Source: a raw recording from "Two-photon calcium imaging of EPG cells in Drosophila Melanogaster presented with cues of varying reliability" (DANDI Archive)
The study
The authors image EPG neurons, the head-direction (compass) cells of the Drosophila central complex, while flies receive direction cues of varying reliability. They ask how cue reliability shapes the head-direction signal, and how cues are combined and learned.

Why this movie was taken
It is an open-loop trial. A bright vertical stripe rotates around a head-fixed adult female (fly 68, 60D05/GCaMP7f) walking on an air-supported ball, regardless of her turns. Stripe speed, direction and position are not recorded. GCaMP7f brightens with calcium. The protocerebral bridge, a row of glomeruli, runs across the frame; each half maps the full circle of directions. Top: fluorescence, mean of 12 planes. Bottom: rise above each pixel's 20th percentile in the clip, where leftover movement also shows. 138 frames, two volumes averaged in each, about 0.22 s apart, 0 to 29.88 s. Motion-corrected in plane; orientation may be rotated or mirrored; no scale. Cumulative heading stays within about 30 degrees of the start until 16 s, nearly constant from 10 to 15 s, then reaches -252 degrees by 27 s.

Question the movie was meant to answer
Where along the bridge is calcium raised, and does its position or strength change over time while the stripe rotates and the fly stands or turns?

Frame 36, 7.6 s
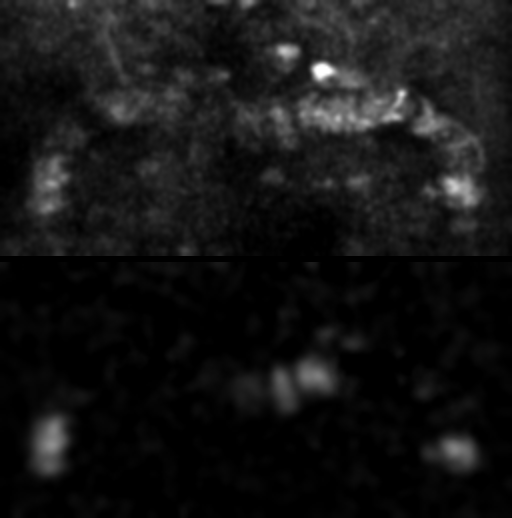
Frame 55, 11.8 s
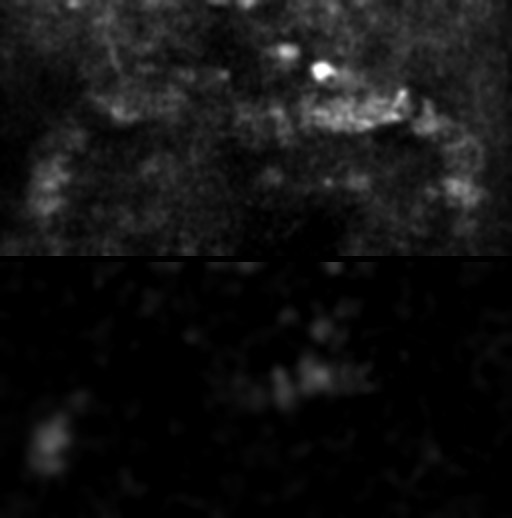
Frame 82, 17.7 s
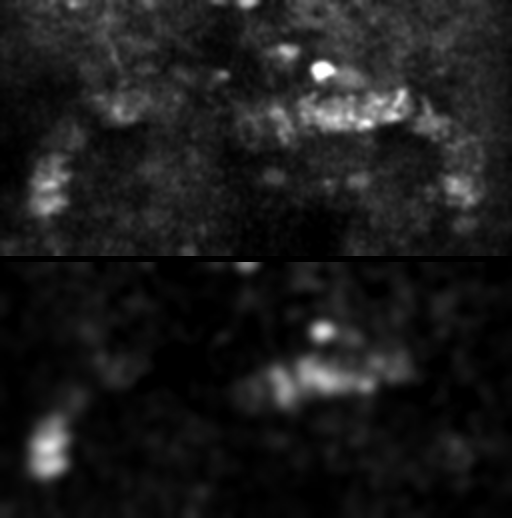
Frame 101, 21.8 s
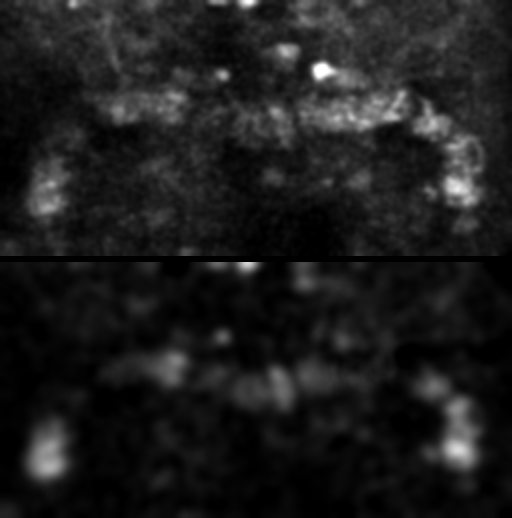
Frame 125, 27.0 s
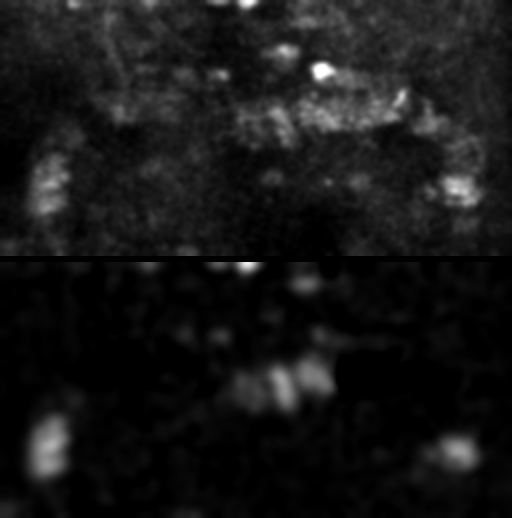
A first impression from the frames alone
The outermost glomerulus is active in two phases of the cycle, with its lateral neighbours and again with the midline end. Seen: it joins the lateral chain (6.8, 8.5, 18.8, 20.3 s) but also stays lit alone while its lateral neighbours are dark and the midline end plus the other half's lateral tip are active (5.9, 7.6, 10.0, 19.6, 25.5, 27.0, 27.3 s). It is the strongest site at 26.4 s. Established: with eight headings per half, a ninth glomerulus would repeat the heading of the first, and EPGt cells, a related type, innervate glomerulus 9. Inference: the spot could be glomerulus 9, or merged 8 and 9, so the double timing would be the wrap of the heading map and not only slow clearance or uneven labelling. Whether this driver labels EPGt cells here is unknown. The pairing is absent at 2.0 s and weak or absent at 11.8, 13.5 and 29.0 s, so a purely anatomical duplicate does not explain everything.

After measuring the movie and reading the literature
Compass map wraps around at the outer glomerulus
The outermost spot of the fly's compass structure lights up both with its outer neighbours and with the middle of the structure, most likely because it sits at the cut end of a circular direction map already known from wiring, so an extra ninth spot is not needed, though a small one cannot be excluded.

Two tests that would settle the cell type could not be run: plane-by-plane segmentation and the anatomy of this driver. What follows is timing evidence from four open-loop movies of two flies.

The observation is real. In the main movie the outermost spot is raised with its lateral neighbours, and also stays raised when they are dim and the midline end and the other half's tip are bright (frames 28, 36, 91, 118, 125, 126). At frame 47 the midline end is weak. The pairing is missing at frame 10 and weak at 55, 63 and 134.

The reader was right about a wrap of the heading map; a ninth glomerulus is not needed for it. EPG cells project from alternating ellipsoid-body wedges to the left and right bridge, so the copies are interleaved by 22.5 degrees (connectome paper). On that ring, glomerulus 8 of one half should lie between glomeruli 2 and 1 of the other, beside the seam (inference).

The pixels agree. In 4 of 4 movies the non-negative fit of the tip rests mainly on the opposite half's two innermost boxes, with none on its outer tip. In 4 of 4 the mirror holds: the innermost left box is a mix of the right midline end and the right tip. In the main movie the pair explains 90% of the tip's variance, the best of 28 pairs, against at most 13% for time-shifted data. A glomerulus 9 pair is worse in 4 of 4 movies after deconvolving a 0.4 s decay, and in 3 of 4 raw. Signal from the right midline end does reach the innermost left box, but the part farthest from it predicts the tip best.

Several measurements go the other way. The same fly's second movie slightly prefers the glomerulus 9 pair in raw and high-pass data. A pair with no wrap does as well as, or better than, the wrap pair in some fast-signal tests. Three of four fitted tip angles (291, 302, 284, 286) have intervals missing the predicted 292.5, and one glomerulus in fly 68 is about 27 degrees off; box spacing is assumed equal. The main movie's tip has a stronger second harmonic than the predicted mean (1.39 v 0.40), and in 15982052 its tuning shows two peaks on few frames. A small glomerulus 9 contribution therefore remains possible, since 12 planes are averaged.

That a broad bump dwelling on both sides of the seam causes the double timing is inferred. Slow clearance from the neighbour fails in the main movie. Fly 8 agrees only in order, and fly 65 was untestable. The source paper infers one bump position from the bridge and so assumes the wrap. I judge this known wiring seen in activity.

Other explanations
1. Tip is glomerulus 9 (EPGt): about 5%. It should sit between L1 and L8. Worse in 4 of 4 movies after deconvolution, in 3 of 4 raw and high-pass; slightly better in the same fly's second movie raw and high-pass. In midline-only frames the tip follows L1 (r 0.70-0.88) better than L8 (-0.17 to 0.57) in 4 of 4. EPG itself is named for glomeruli 1-8.

2. Merged 8+9: about 10%. Adding L8 changes CV R2 by -0.01 to +0.04 raw, up to +0.06 high-pass in the main movie (0.53 to 0.59). L8 has zero non-negative weight in 4 of 4. Tip sub-regions look alike in the main movie, but averaging 12 planes could mix two glomeruli, so this is not excluded.

3. Slow clearance from the lateral neighbour as main cause: under 5%. Smoothing the neighbour with 0.2-10 s decays gives R2 0.69 at most and 0.18 high-pass, against 0.90 and 0.58 for L2+L1 (main movie only).

4. Projection or leakage. The L1 box picks up R1-like signal at its medial edge (its thirds correlate with R1 0.56, 0.72, 0.86). But the third farthest from R1 predicts the tip best (CV R2 with L2 0.90 v 0.83), so contamination does not create the relation. Tip and L1/L2 lie across the field. Background or motion: under 2%.

5. Uneven labelling can change brightness but not timing (established reasoning).

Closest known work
Nearest: PMC9477501 (opened), fly central complex connectome. Same: wedges alternate left/right, 22.5-degree offset, 45-degree steps; EPGt only in L9/R9, between the edge angles of glomeruli 1 and 8. Differs: anatomy; no such activity trace in the passages read. It cites Lyu et al. 2020 as physiological confirmation (not opened). Left as new: only an activity example in a raw recording.

PMC6283239 (opened): E-PG is glomeruli 1-8, E-PG_T glomerulus 9. Differs: anatomy; the passages read do not give R60D05 labelling.

PMC5440168 (opened): R60D05 labels E-PG; one wedge maps to one bridge glomerulus. Differs: studies P-EN and velocity integration.

PMC4407839 (Wolff 2015): tried, not available.

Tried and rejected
Slow-decay model: rejected in the main movie. L1+L8 and L2+L1+L8 models: worse or little gain, except the same fly's second movie. Tip sub-regions: no second compartment seen. Pixel phase map: uninformative at the tip, which has little first harmonic. Fixed-cycle phase tuning was replaced by decoding position from the opposite half. L1-box contamination by R1 tested: present at its medial edge, not the cause. Fly 65 could not be segmented. Fly 8 boxes too coarse for angles. Decoder turn counts not interpreted. No plane-by-plane or anatomical test was possible.

